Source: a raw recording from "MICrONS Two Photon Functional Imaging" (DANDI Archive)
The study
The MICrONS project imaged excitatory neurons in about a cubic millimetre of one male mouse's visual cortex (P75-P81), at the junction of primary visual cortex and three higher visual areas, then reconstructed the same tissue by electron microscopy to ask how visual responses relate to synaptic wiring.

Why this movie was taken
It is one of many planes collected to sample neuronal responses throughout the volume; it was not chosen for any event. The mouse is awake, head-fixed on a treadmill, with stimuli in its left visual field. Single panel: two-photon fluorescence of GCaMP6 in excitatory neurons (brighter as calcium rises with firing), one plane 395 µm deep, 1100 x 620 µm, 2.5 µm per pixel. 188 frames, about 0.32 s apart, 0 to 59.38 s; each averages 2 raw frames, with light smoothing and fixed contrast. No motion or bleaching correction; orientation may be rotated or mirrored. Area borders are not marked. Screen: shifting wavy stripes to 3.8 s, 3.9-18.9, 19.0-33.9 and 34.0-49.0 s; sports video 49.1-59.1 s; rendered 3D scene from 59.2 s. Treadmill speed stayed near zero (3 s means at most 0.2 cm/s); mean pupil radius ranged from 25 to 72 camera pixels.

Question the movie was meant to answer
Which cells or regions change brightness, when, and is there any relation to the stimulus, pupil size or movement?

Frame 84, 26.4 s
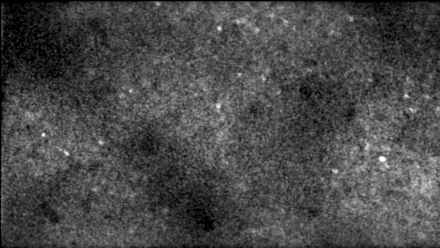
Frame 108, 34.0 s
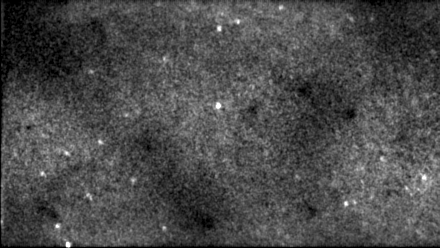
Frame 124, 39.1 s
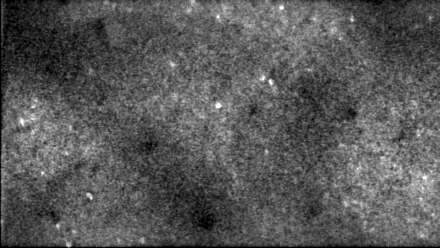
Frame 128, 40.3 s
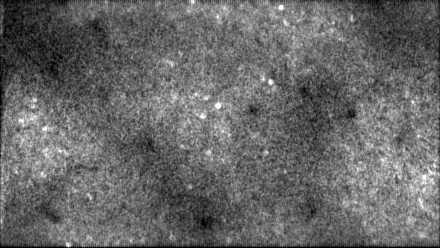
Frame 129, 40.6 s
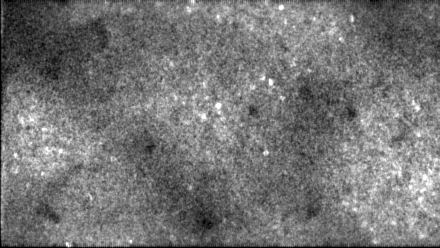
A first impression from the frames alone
Two distant neurons light together in both long pupil dilations, under two different stimuli, while neuropil is dim. Seen: a left-hand spot is bright from about 25.4 to 33.7 s, then again at the same place from about 54.9 to 59.4 s. An upper spot is bright from about 27 to 34 s and again at the same place from 54.0 to 57.5 s. Neither stands out in the sampled frames between these periods, including the 40-48 s neuropil swell. Both periods fall in the long dilations, the first with stripes and the second with sports video. The notes treat these as unrelated bursts and do not link the two periods. Inference: they may belong to a sparse ensemble that follows internal state, with a sign opposite to the bulk neuropil, so the population would be reorganised by arousal rather than scaled by it. Main alternative: a posture-linked shift in focus during dilation brings the same two cells into the plane both times. With only two epochs, chance is also possible.

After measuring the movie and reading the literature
Two distant neurons twice active together, cause open
Two mouse visual-cortex neurons about 560 µm apart really did light up together twice in one minute while the pupil was widening, but one was silent in an earlier widening and only these 2 of 218 strongly active cells did this, so a link to arousal is not shown.

What would decide this could not be done here: correlating the two cells with pupil over the full scan, comparing repeated clips, and checking focus against a structural stack. The cause is therefore untested; what follows is what one minute shows.

The spots are real. Two soma-sized objects, about 560 µm apart, brighten from about 25 to 37 s and again from about 54 s, at the same pixel and with nearly identical shapes. Onsets agree to 0.3-0.6 s both times, and the bulk signal is dim (5, 19). The upper cell's raw brightness rises by about half. The left cell's rises by only a tenth; much of its visibility comes from darker surroundings, but after neuropil correction both exceed all 600 random sites several-fold (14, 19).

The reader's account leaves out a dilation. The clip contains three. In the first, at a pupil size like the last and with the bulk equally dim, the upper cell is silent and the left cell weak (5, 14). Pupil state alone therefore does not recruit the upper cell.

Is there an ensemble? Only 2 of 218 strongly active cells fit, fewer than the 4.5 that independent shuffling gives (15, 30). No other movie of four shows an excess of such cells (15), and lagged pupil-following is at chance in this movie (30). A looser lagged test does find an excess in one other movie, and a zero-lag test in another (10, 30).

Chance is not a comfortable answer either. These two cells are unusually strong in both epochs: at matched strength, shuffling gives 0.15-0.23 cells, not two (p = 0.007-0.02). With no chosen windows, 3 of 5,605 pairs of repeatedly bursting cells are this correlated, against 0.44 expected (30). The cells were picked after the fact and share bulk signal with others, so these values overstate the case, but they suggest common drive.

That drive may be arousal, visual content or spontaneous activity. Both cells lead the pupil by about 4 s and decline before its peak (14). Each epoch also begins 5-6 s into an unrepeated clip.

Focus is unlikely: background texture in the first dilation matches the second as well as the third does, while the upper cell differs, and a neighbour behaves differently (14, 19). Averaging and smoothing cannot create this; using about 1% of the recording can make coincidence look like a rule.

The passages read in the source paper do not report it (4, 13). Arousal-related ensembles of excitatory cells across areas are already described (28), so what is new is this pair alone. I put activity unrelated to arousal at about 50%, state-linked cells at 41%, and focus or contrast at 9%.

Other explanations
1. State-linked individual cells (the first reader's idea, narrowed from an ensemble to two cells), about 41%.
For: the strength-matched and pair tests above; L on in 3 of 3 dilations; r 0.88/0.80 with pupil about 4 s later [14]; weaker partners at (277,20), (369,104), (56,158), r 0.71-0.85 [14]; pupil-related excess in 1 of 4 other movies on each of two looser tests [10, 30].
Against: U on in only 2 of 3; no excess of pupil-following cells in this movie at any lag tried; the partner (277,20) gains only after neuropil correction (+230/+369) while its raw brightness falls, and (369,104) is weak in the third dilation (z 1.3) [14, 19].

2. Focus shift with dilation, about 7%.
For: background texture differs slightly between states (0.79-0.84 across, 0.86-0.90 within); D1-D2 is 0.82 and D2-off 0.79-0.81 [14, 19].
Against: the first dilation's texture matches the second's (0.86) at least as well as the third's does (0.82), yet U is silent in the first [19]. A cell about 50 µm from U, at (219,28), is on in the first two and off in the third (z 12.4, 14.8, -2.8) [14]. The measure sees lateral shifts (0.92 at 1 px, 0.80 at 2 px) but is not calibrated for depth.

3. Neuropil dimming alone, about 2%: it explains much of L's visibility, but no random site approaches either cell after correction [19].

4. Different cells in the two epochs: unlikely (same pixel, patch r 0.96-0.98) [1, 14].

Processing: averaging 2 raw frames and 0.6 px smoothing cannot create separate somata with matching multi-second bursts. The excerpting can mislead: 375 of 40,000 raw frames (about 1%) and three slow pupil cycles make coincidence look like a relation.

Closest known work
Nearest opened: PMC11136495 (passages). Two-photon mesoscope imaging of GCaMP6s excitatory neurons; spatially heterogeneous ensembles across areas coordinated with movement and arousal, single-cell correlations shown, mean pupil correlation positive in VISp; clustering similar with and without online z correction. Same: distant cells sharing a relation to state. Differs: 20-min sessions with walking and whisking measured. Left as new: only this particular pair, on in 2 of 3 dilations while bulk is dim, with cause untested.

PMC5883328 (opened, 27): voltage imaging; arousal effects depend on region, some hyperpolarising (S1b, LM). Differs: no single cells.

PMC8152899 (opened, 29): LGN units positively, negatively or not correlated with pupil. Differs: thalamus, cell-type based.

PMC5105162 (abstract only, 12): noradrenergic axons track rapid dilation, a possible route to cells leading pupil. Differs: axons.

PMC8853659, PMC10238096 (abstracts only, 11): diverse arousal effects; neuromodulatory axons track pupil.

Reimer 2014, Vinck 2015 and Stringer 2019 were tried by recalled id and were not available [20-22]: leads from memory, not tests.

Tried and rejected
- Zero-lag pupil count, main movie: 28 of 494 sites with r > 0.5 against 37.9 expected (p = 0.56) [10].
- Lagged pupil count (0-6 s), main movie: 10 of 218 with r > 0.6 against 20.2; 3 with r > 0.75 against 3.1 [30].
- The plain both-dilations count (p = 0.95) was first taken as showing chance; the strength-matched version (p = 0.007-0.02 at z > 9; 0.49 at z > 5; 0.11 at z > 7) weakens that, so the chance probability was lowered [30].
- Reverse pattern (on in low-pupil epochs): excess in main (8 against 3.4) and rec_15988238 (20 against 5.6), p = 0.03 in rec_15988235 and rec_15988227, none in rec_15988233 [15]; not independent of bulk signal.
- Drift (at most 0.4 px) [1] and saturation (0.05% of pixels) [10] rejected.
- Detector: sign-flipped peaks 20 against 494 positive in main, up to 103 against 781 elsewhere [10]; it recovers both target cells.

